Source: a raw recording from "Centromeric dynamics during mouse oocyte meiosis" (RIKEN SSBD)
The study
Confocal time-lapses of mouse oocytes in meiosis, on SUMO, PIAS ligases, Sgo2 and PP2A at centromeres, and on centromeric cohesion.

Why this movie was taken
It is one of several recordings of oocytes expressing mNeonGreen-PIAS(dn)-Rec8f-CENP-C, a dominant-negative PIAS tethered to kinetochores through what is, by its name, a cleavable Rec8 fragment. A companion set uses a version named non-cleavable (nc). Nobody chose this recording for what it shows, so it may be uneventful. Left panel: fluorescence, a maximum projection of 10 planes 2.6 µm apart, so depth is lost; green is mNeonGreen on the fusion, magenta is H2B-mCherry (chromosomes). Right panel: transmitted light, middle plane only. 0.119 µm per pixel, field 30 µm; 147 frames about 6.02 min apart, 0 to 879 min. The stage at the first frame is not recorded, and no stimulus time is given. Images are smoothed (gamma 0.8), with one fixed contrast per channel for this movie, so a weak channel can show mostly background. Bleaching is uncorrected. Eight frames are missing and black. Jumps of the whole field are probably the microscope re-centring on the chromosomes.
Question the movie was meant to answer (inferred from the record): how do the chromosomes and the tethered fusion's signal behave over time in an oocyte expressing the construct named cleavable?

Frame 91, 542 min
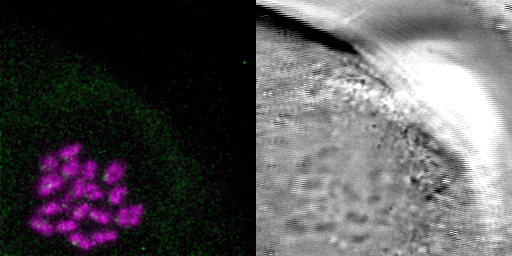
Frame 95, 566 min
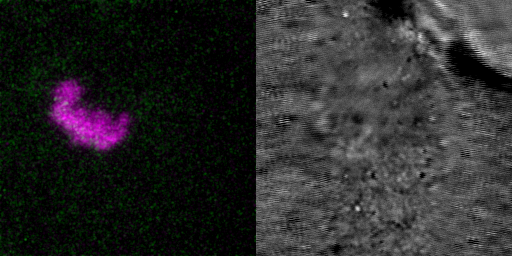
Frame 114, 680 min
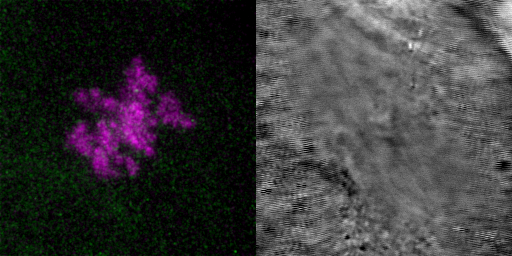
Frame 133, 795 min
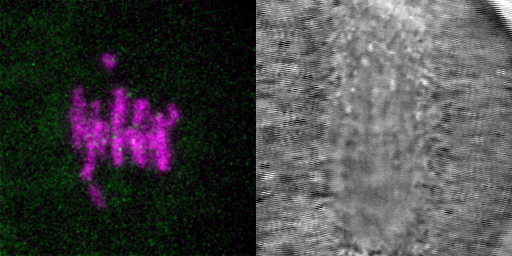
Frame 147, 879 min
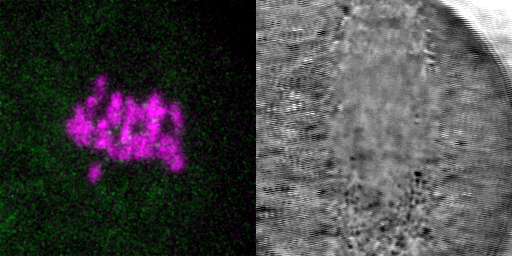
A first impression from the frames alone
Small stray chromosome bodies persist on the meiosis II spindle for more than two hours. Seen: detached H2B-mCherry bodies lie poleward of the plate on one or both sides in nearly every sampled frame from 753 to 879 min. Earlier measurements in the notes put isolated strays at about 3% of the oocyte's chromatin signal, nearer a chromatid (2.5%) than a dyad (5%). Known: sisters should stay joined at centromeres until anaphase II, and single chromatids cannot attach stably to both poles. Inference: some centromeric cohesion was lost early, which could follow from displacing SUMO ligation at kinetochores. A non-cleavable companion also had chromatid-sized strays, so the effect may belong to the tether or to culture rather than to cleavage.

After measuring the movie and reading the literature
Loose chromatid-sized bodies on an egg's second spindle
In one of four mouse egg cells carrying a SUMO-blocking tether named cleavable, bodies about half the size of a whole chromosome hung off the second meiotic spindle for over two hours, which suggests, without proving it, that a few sister chromatids had come apart too early.

Sister chromatids should stay joined at the centromere from anaphase I until anaphase II. The decisive tests, centromere counts on spreads, per-plane signal and untethered oocytes, cannot be run on this record, so what follows is about size and persistence, not about cohesin or SUMO.

Seen. This oocyte divides at about 550 min and builds a meiosis II spindle. From 741 to 879 min, 21 of 23 readable frames hold at least one chromatin body off the plate, up to four at once, and on both sides in 9 of 23. Bodies rejoin the plate, so the class persists while individuals are not followed. Their median is 2.4% of chromatin, 2.2-2.7% over thresholds and gamma handling. By the same code, bivalents earlier in this movie give 5.4-5.7% and isolated dyads in cleavable siblings 4.1-5.2%; these are wider, 2.0-2.2 against 1.5 µm. A stray has 0.26-0.31 of a bivalent's signal, where a chromatid predicts 0.25.

Could the projection make this? Overlap in the side-on plate would inflate stray size. Gaps between planes would shrink it, and they do: dim strays measure 1.85%, bright ones 2.57%. The bright half is still chromatid-like, but strays are dimmer than sibling dyads, and three detections are dyad-sized. I therefore hold single chromatids at about 75%, with dimmed dyads the main rival.

Other oocytes. Chromatid-sized strays occur in 1 of 4 cleavable and 2 of 2 evaluable non-cleavable oocytes; one further non-cleavable oocyte was not testable. That leans towards the non-cleavable tether, but p = 0.20 one-sided, so no group difference is shown. One negative sibling is end-on and could hide strays.

Untested. The cause is open. Remaining fusion does not sort the oocytes: this one has little, L51 keeps more without strays, and bleaching confounds both. Young unperturbed oocytes elsewhere show 15% with misaligned chromosomes. The apparent late onset, about 190 min after anaphase I, may only be when clumped chromosomes resolve.

Known. The probable source, Ding et al. 2018, could not be opened; it is cited for SUMO and PIAS maintaining pericentromeric cohesion after anaphase I. The nearest papers I opened report partial single-sister phenotypes after Mps1 inhibition (PMC5612927) and live single chromatids after loss of centromeric cohesin (PMC8629431). What remains new is one cleavable-tether oocyte with measured chromatid-sized strays: a new case of a known kind, of modest interest.

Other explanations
1. Spontaneous, culture- or imaging-induced early sister separation unrelated to the construct (about 35% as cause). For: 1 of 4 cleavable oocytes, little fusion left. Against: three siblings under similar imaging lack it. Not testable without untethered controls.
2. Intact unaligned dyads dimmed by lying between planes (about 17%). For: 2.6 µm planes, measurable depth effect, three dyad-sized detections, baseline misalignment of 15% in young oocytes elsewhere. Against: the bright half still gives 2.57%, and bodies are narrower (1.5 against 2.0-2.2 µm), which dimming alone at a relative threshold would not readily give.
3. Fragments or H2B debris (about 5%). Against: consistent size and elongated shape. nc L23's 1.8% median leaves room for fragments there.
4. Segmentation noise (under 2%): visible by eye, stable over thresholds.
5. Single chromatids already delivered by an abnormal anaphase I rather than released in meiosis II. Not excluded: bodies are first resolved at frame 124, about 190 min after anaphase I, and chromosomes are clumped before that.

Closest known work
Nearest opened: PMC5612927 (passages read): Mps1 inhibition with reversine gives single sister chromatids in 82% of metaphase II oocytes, 31% of oocytes having fewer than 20% single sisters; same partial outcome, different cause, fixed spreads.
PMC8629431 (passages read): H2B-mCherry live imaging; chromosomes lacking centromeric cohesin become single chromatids after meiosis I; same appearance, different cause.
PMC12436617 (passages read): single sisters in MII spreads with uninhibited separase; cites Ding 2018 for SUMO.
PMC5454377 (passages read): misaligned chromosomes in 45% of old and 15% of young fixed MII oocytes, with PSCS rising in old mice.
PMC8013787 and PMC10172491, passages read: no SUMO-oocyte cohesion result found.
Ding et al. 2018: not opened.
Left as new: only that one oocyte with the cleavable tether shows chromatid-sized strays, measured live.

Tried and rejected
Counting all bodies in the MII plate: too crowded, 2-7 components. Tracking single strays: identity lost at 6 min in projection. Fusion retention as predictor: L51 keeps fusion without strays, main has strays with little fusion. A group difference between cleavable and non-cleavable: not significant at 1/4 versus 2/2. By-eye list of two-sided frames: replaced by the measured list. view_frames on other4 failed; viewed by script.

